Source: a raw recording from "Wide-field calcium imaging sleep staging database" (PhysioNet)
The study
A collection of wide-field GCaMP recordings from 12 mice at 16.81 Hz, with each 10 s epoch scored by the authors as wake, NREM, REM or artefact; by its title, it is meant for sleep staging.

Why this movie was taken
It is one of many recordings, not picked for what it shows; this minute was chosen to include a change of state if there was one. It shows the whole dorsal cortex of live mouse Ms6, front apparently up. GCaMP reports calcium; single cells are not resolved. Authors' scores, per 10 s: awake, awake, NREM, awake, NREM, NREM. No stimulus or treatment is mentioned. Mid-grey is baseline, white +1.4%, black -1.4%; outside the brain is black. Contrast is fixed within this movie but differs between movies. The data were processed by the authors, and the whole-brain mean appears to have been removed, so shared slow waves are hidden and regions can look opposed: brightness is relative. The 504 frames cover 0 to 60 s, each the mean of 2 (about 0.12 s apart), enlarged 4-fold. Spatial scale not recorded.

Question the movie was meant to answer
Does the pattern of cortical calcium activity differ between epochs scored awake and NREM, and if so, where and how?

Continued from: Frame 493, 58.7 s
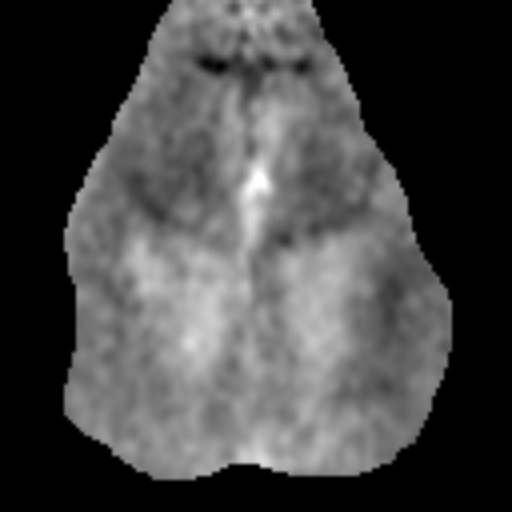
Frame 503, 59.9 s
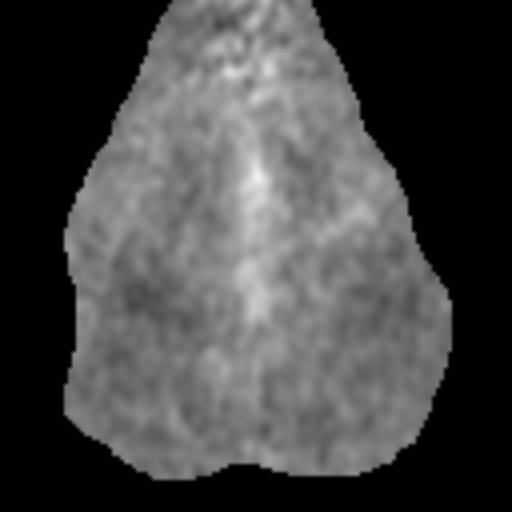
The cortex lets the posterior active phase end, faster in one hemisphere than the other, and finishes with modest regional contrast. By 58.9 s frontal-motor cortex is back near baseline and the parietal highs have shrunk to paired compact patches. One patch fades by 59.0 s while its partner persists, as retrosplenial-visual cortex dips, and by 59.3 s only weak medial parietal activity remains. These patches outlast the dark arcs and midline flare, so they are probably neuronal, whereas the quick loss of the arcs fits brief movement. The lateral low I called neuronal at 58.7 s vanished with the arcs, so that reading is less secure.

Lateral frontal cortex on the slower side is then briefly more active. By 59.9 s somatosensory-parietal areas are low on both sides, mildly at first and more clearly in the last frame, and the frontal sinus turns from dark to bright, possibly vascular.

Over this minute the front-back balance varied more in every NREM-scored epoch (standard deviation 0.51 to 0.66%) than in any awake-scored one (0.26 to 0.41%). Awake-scored epochs still contain similar single swings, so the states differ in how strongly and how often the cortex alternates, not in a pattern found in only one of them.

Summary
Cortical neurons share thalamic and callosal input, so matching areas of the two hemispheres tend to be active together, while frontal and posterior areas can alternate. GCaMP sums this activity over many cells. Early on (0 to 9.5 s), the awake-scored cortex showed weak, shifting, partly one-sided activity. A front-back split appeared at 9.9 s and dissolved by about 13 s, then a focal somatosensory patch rose at 13.5 to 13.7 s and broad activation followed from 14.9 to 17 s. In the first NREM-scored epoch, an abrupt bilateral swing came at 21.3 s and frontal-motor cortex dipped repeatedly from 22.8 to 27.3 s. Smaller swings continued after the awake score returned, notably at 35.0 to 35.9 s and 38.4 s. From 40 s, scored NREM, bilateral alternation dominated: posterior leads at 41.7 and 45.6 s, a frontal lead with parietal lows at 51.4 to 53.8 s, a posterior lead at 54.8 s and a frontal one at 57.3 s. Slow-wave silent and active phases could produce this, but blood, movement and mean removal also shape the maps. Contrast was modest by 59.9 s.

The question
Yes within this minute, as a difference of degree. The balance between frontal-motor and parietal cortex varied more in each of the three NREM-scored epochs (standard deviation 0.51, 0.66 and 0.55%) than in any awake-scored one (0.26, 0.41 and 0.31%), and exceeded 0.4% for about half of NREM time against a fifth of awake time. Frontal cortex was also more alike across the hemispheres in the later NREM epochs than in the first and fourth epochs. No pattern belonged to one state: an awake-scored epoch held a strong split (9.9 to 12 s), NREM held quiet moments (48.1 to 48.9 s), and nothing visibly switched at 30 s. The difference may not generalise. Of four other recordings measured alike, one of this mouse separated the states, one of another mouse leaned the same way with overlap, and two did not. Mean removal hides shared slow waves, probably the most useful difference, and without EEG or behaviour here I cannot check the scores.

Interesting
1. Parietal cortex stayed low on both sides for about 2.4 s (51.4 to 53.8 s) while frontal-motor cortex stayed relatively active. This may be an infra-slow regional alternation, or grouped slow waves. I am fairly sure of the pattern, but not its cause. Local electrodes in both areas, with mean-retained, blood-corrected imaging, would test it.

2. The frontal sagittal sinus followed frontal-motor activity by about 1.2 s with opposite sign (correlation -0.6), darkening after frontal rises and brightening after falls; two other recordings of this mouse showed the same sign with lags of 0.6 to 1.1 s. Blood volume lags spiking by about 1.2 s in NREM mice (PMC7758068), so residual blood absorption is likely, with moderate confidence, although a hidden whole-cortex signal could add to it. A calcium-independent reflectance channel would decide.

3. Splits in awake (9.9 s) and NREM (45.4 and 58.6 s) epochs began alike: a midline flare and dark posterior midline, then sharp frontal lows. The first two also shared a flare at one lateral frontal edge (11.2 to 11.7 s and 47.4 to 47.6 s). Brief movements or microarousals may cause them. The resemblance is clear, the cause uncertain. Video and EMG could separate movement from neuronal activity.

